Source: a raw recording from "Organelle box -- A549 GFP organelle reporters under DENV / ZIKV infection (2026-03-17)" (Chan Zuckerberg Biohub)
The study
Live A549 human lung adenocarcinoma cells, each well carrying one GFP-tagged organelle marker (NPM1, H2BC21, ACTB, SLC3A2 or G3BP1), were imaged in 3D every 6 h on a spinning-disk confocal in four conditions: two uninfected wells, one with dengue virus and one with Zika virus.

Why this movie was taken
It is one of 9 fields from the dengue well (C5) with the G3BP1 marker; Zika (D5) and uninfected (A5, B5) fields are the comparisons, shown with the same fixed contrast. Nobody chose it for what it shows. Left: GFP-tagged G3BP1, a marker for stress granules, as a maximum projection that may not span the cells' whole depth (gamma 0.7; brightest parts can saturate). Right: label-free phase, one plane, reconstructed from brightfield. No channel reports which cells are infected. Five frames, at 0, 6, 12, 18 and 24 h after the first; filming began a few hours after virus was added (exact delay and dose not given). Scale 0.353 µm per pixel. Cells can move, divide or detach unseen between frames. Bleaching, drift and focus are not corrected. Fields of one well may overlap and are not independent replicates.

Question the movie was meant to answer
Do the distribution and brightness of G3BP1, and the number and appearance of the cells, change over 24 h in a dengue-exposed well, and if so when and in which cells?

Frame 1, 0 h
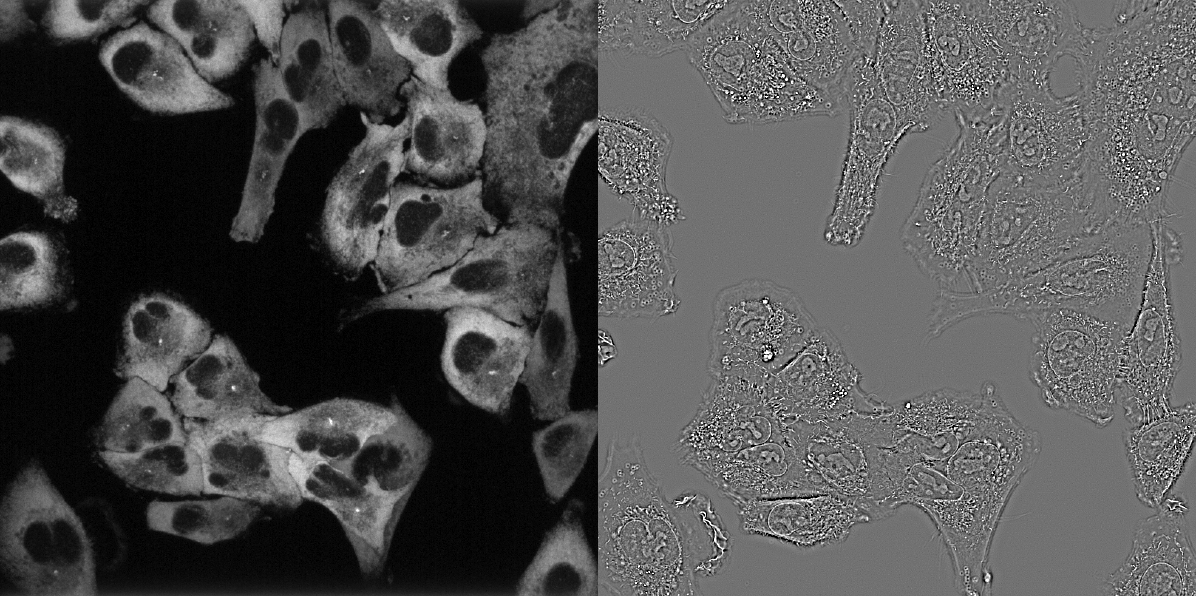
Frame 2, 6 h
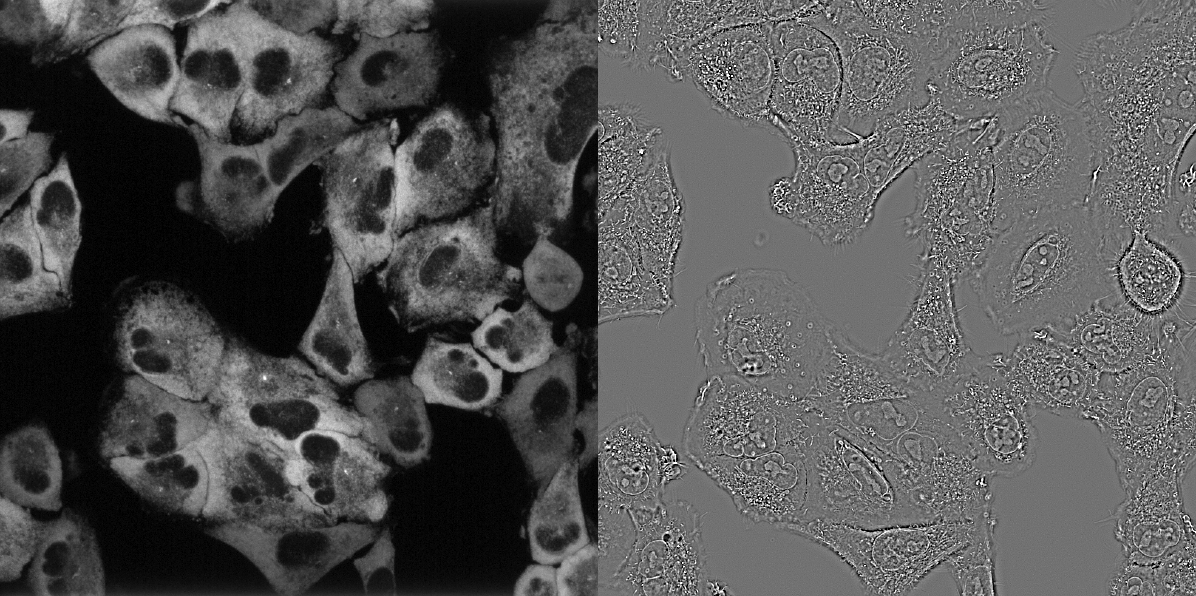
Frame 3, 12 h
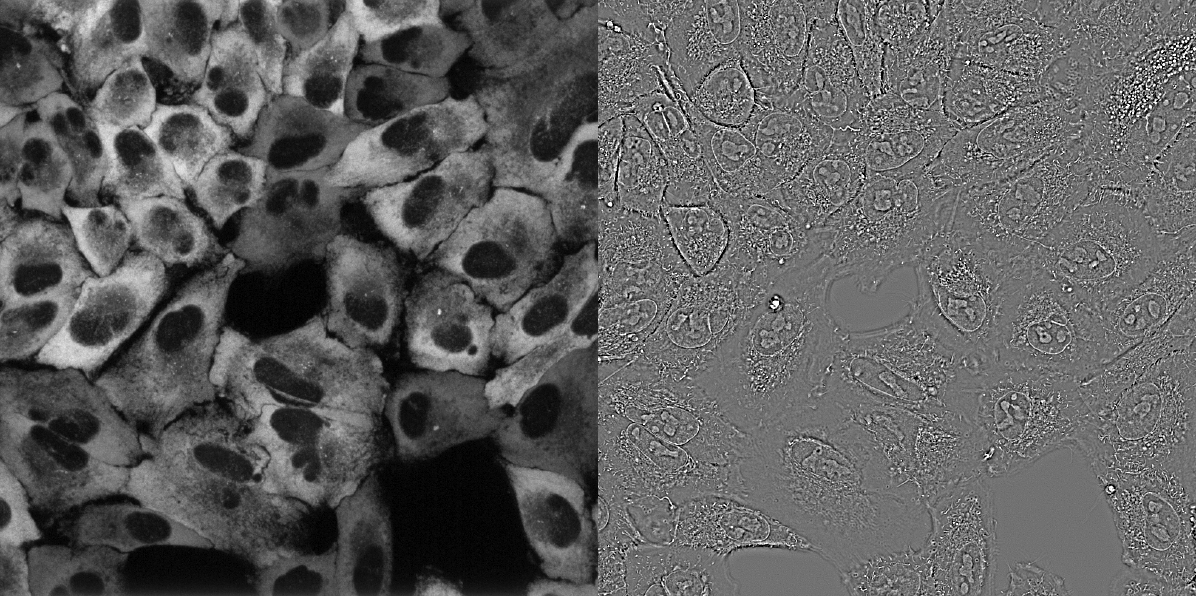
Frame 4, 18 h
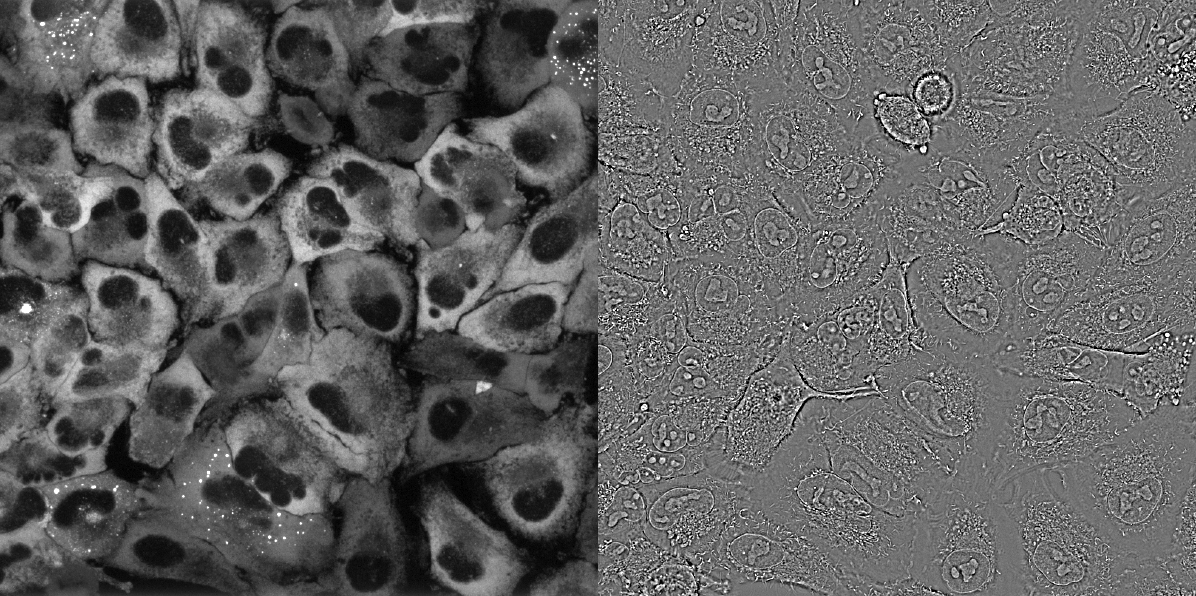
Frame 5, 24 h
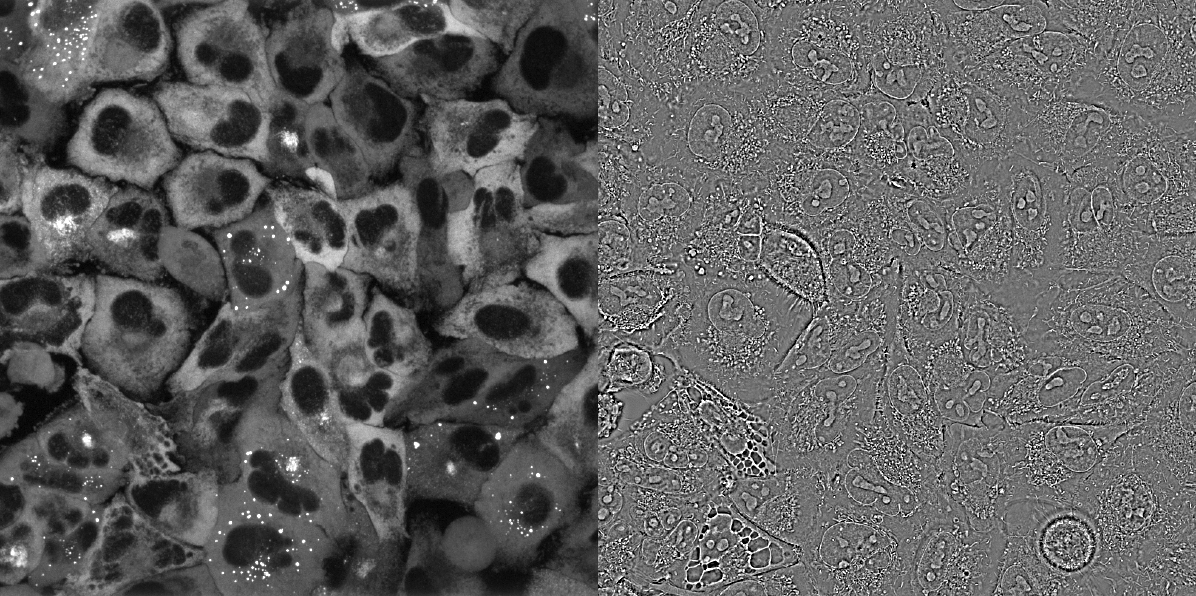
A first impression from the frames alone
Juxtanuclear G3BP1 mass forms within one interval in the bay of a lobed nucleus, perhaps bypassing a scattered-granule stage. Seen: at 24 h three cells carry a grainy, near-saturated G3BP1 mass beside the nucleus, and two of them are neighbours. In one, the mass sits between several nuclear lobes. At 18 h a dim cell with a similarly lobed nucleus lies in nearly the same place and shows neither scattered granules nor a mass. Established: microtubule transport can collect cargo at the centrosome, aggresomes form there, and dengue remodels perinuclear ER. Inference: this may be a second assembly route, with G3BP1 recruited to a pre-existing centrosome, Golgi or viral replication site, rather than ordinary cytoplasmic granules that later gather. A scattered stage shorter than 6 h could have been missed, and identity rests on nuclear shape and position.

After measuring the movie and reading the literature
Stress-granule protein piles up beside virus-exposed nuclei
In the dengue- and Zika-exposed fields examined, a stress-granule protein gathers by 18-24 hours into grainy clumps beside some nuclei, usually along with scattered granules but in a few cells without visible ones; what causes it is untested.

The decisive tests, frequent imaging and markers for virus, centrosome and aggresome, cannot be run on these five frames. The clumps are seen; how and why they form is untested.

G3BP1 normally fills the cytoplasm and gathers into droplets when translation stops. The first reader saw it as a grainy clump beside three nuclei at 24 h in a dengue-exposed field and asked whether this bypasses scattered droplets.

All three clumps are real, 30-46 µm2 in area. In the lobed cell the bay is flat at 18 h (0.15-0.17) and peaks at 0.76 at 24 h, with similar surroundings. Shape, neighbours and phase texture suggest the same cell, but this is one match by eye. The left neighbour also has fine speckles.

The pattern repeats: clump detections reach 6, 8 and 9 by 24 h in three fields of one dengue well and 11 in one Zika field. In two uninfected fields the three detections are one granule-filled cell, counted twice, and a cell edge. With one well per virus and two of 17 control fields, this is an association with virus-exposed wells. No channel shows which cells are infected.

A direct route has thin support. By eye, 8 dengue cells carry a mass at 18 h and only 2 lack bright scattered granules, both in one field, beside a granule-filled cell. The other 6 have both forms. Scattered granules without a compact mass are already present at 12 h in dengue field 6, which favours granules first, and Zika masses accompany scattered granules. Peak counts and summed excess brightness in the lobed cell did not change clearly; only the radial profile did.

The maximum projection could stack granules from different depths into an apparent clump. It is unlikely to create the signal, because uninfected cells in the same projection are dimmer there, but compactness cannot be tested without the z-stack.

I put local juxtanuclear condensation in some cells at about 45%, rapid gathering of granules at 33% and aggresome-like storage at 14%.

The record has no paper. eIF2α phosphorylation in dengue-4/Zika-infected A549 peaks at 24 h, fitting the timing; juxtanuclear sfRNA marks replication organelles. The nearest opened paper, PMC10830107, found G3BP1 not enriched in Zika or West Nile replication organelles in RNase L-knockout A549. What remains new is the juxtanuclear mass itself in live dengue- and Zika-exposed A549, not found in ten searches; its identity and route are open.

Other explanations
1. Scattered granules form first and are gathered inward within 6 h (about 33%). For: 6 of 8 dengue mass cells at 18 h carry both; granules at 12 h precede dengue masses; loose clusters in Zika. Against: 2 mass-only cells at 18 h and the flat bay of the lobed cell; neither excludes a short scattered stage.
2. Aggresome or autophagic/lysosomal store of the GFP fusion (about 14%). For: juxtanuclear, compact, organelle-dense; one shrunken, blebbing Zika cell has a mass. Against: most mass cells are flat with intact nuclei; none in two uninfected fields with the same reporter.
3. Projection, overlap or crowding (about 5%). The maximum projection could stack granules from several depths over the thick perinuclear zone and make a loose cluster look like one clump; this cannot be tested without the z-stack. It is unlikely to create the signal itself: uninfected cells in the same projection are dimmer there.
4. Growth of the small juxtanuclear speck seen in uninfected cells (about 3%). Possible seed; no bright one in the lobed cell at 18 h.

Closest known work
Nearest, opened: PMC10830107. A549, G3BP1, flaviviruses. Same: virus-induced G3BP1 granules at 24 h. Differs: fixed RNase L-knockout cells; G3BP1 not enriched in Zika/West Nile replication organelles; viral RNA-G3BP1 condensates after translation inhibitors. Left as new: juxtanuclear G3BP1 masses in live dengue- and Zika-exposed A549, a few without visible scattered granules.
PMC11234502 (opened; review): RNase L bodies in dengue, Zika and West Nile infection hold subgenomic viral RNA; no juxtanuclear mass in the passages read.
PMC13336449 (opened): juxtanuclear sfRNA at replication organelles was masked out of the analysis; G3BP1 binds sfRNA; no such mass in the passages read.
PMC10653888 (opened): late PKR-dependent eIF2α phosphorylation in dengue-4/Zika A549; timing only.
PMC4081823 (opened): G3BP1 in dengue-2; TIAL1 stress granules in HuH-7; no mass in the passages read.
PMC6613768 (opened): Zika in Huh7, most SG proteins not relocalised; cites TIA-1 at perinuclear tick-borne encephalitis replication sites.
PMC12282152 (abstract only): an arterivirus recruits G3BP1 to replication sites.

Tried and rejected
Three automatic mass detectors also marked smooth bright cytoplasm and were not used for counts. The version requiring graininess was used, checked in a gallery; it marks some scattered clusters and cell edges and missed visible masses, e.g. (86,439) at 24 h and (91,520) at 18 h in the main movie and (117,122) at 18 h in dengue 0. The count of 2 of 8 is by eye, unblinded, and small. Phase registration failed. Per-cell scattered counts by radius were contaminated by neighbours. Peak counts did not discriminate: the lobed cell has 3 strong peaks at both 18 and 24 h, controls 1-2; summed excess brightness around it barely changed (102 to 116) because bright neighbours dominate the circle. Only the radial profile shows the new mass.

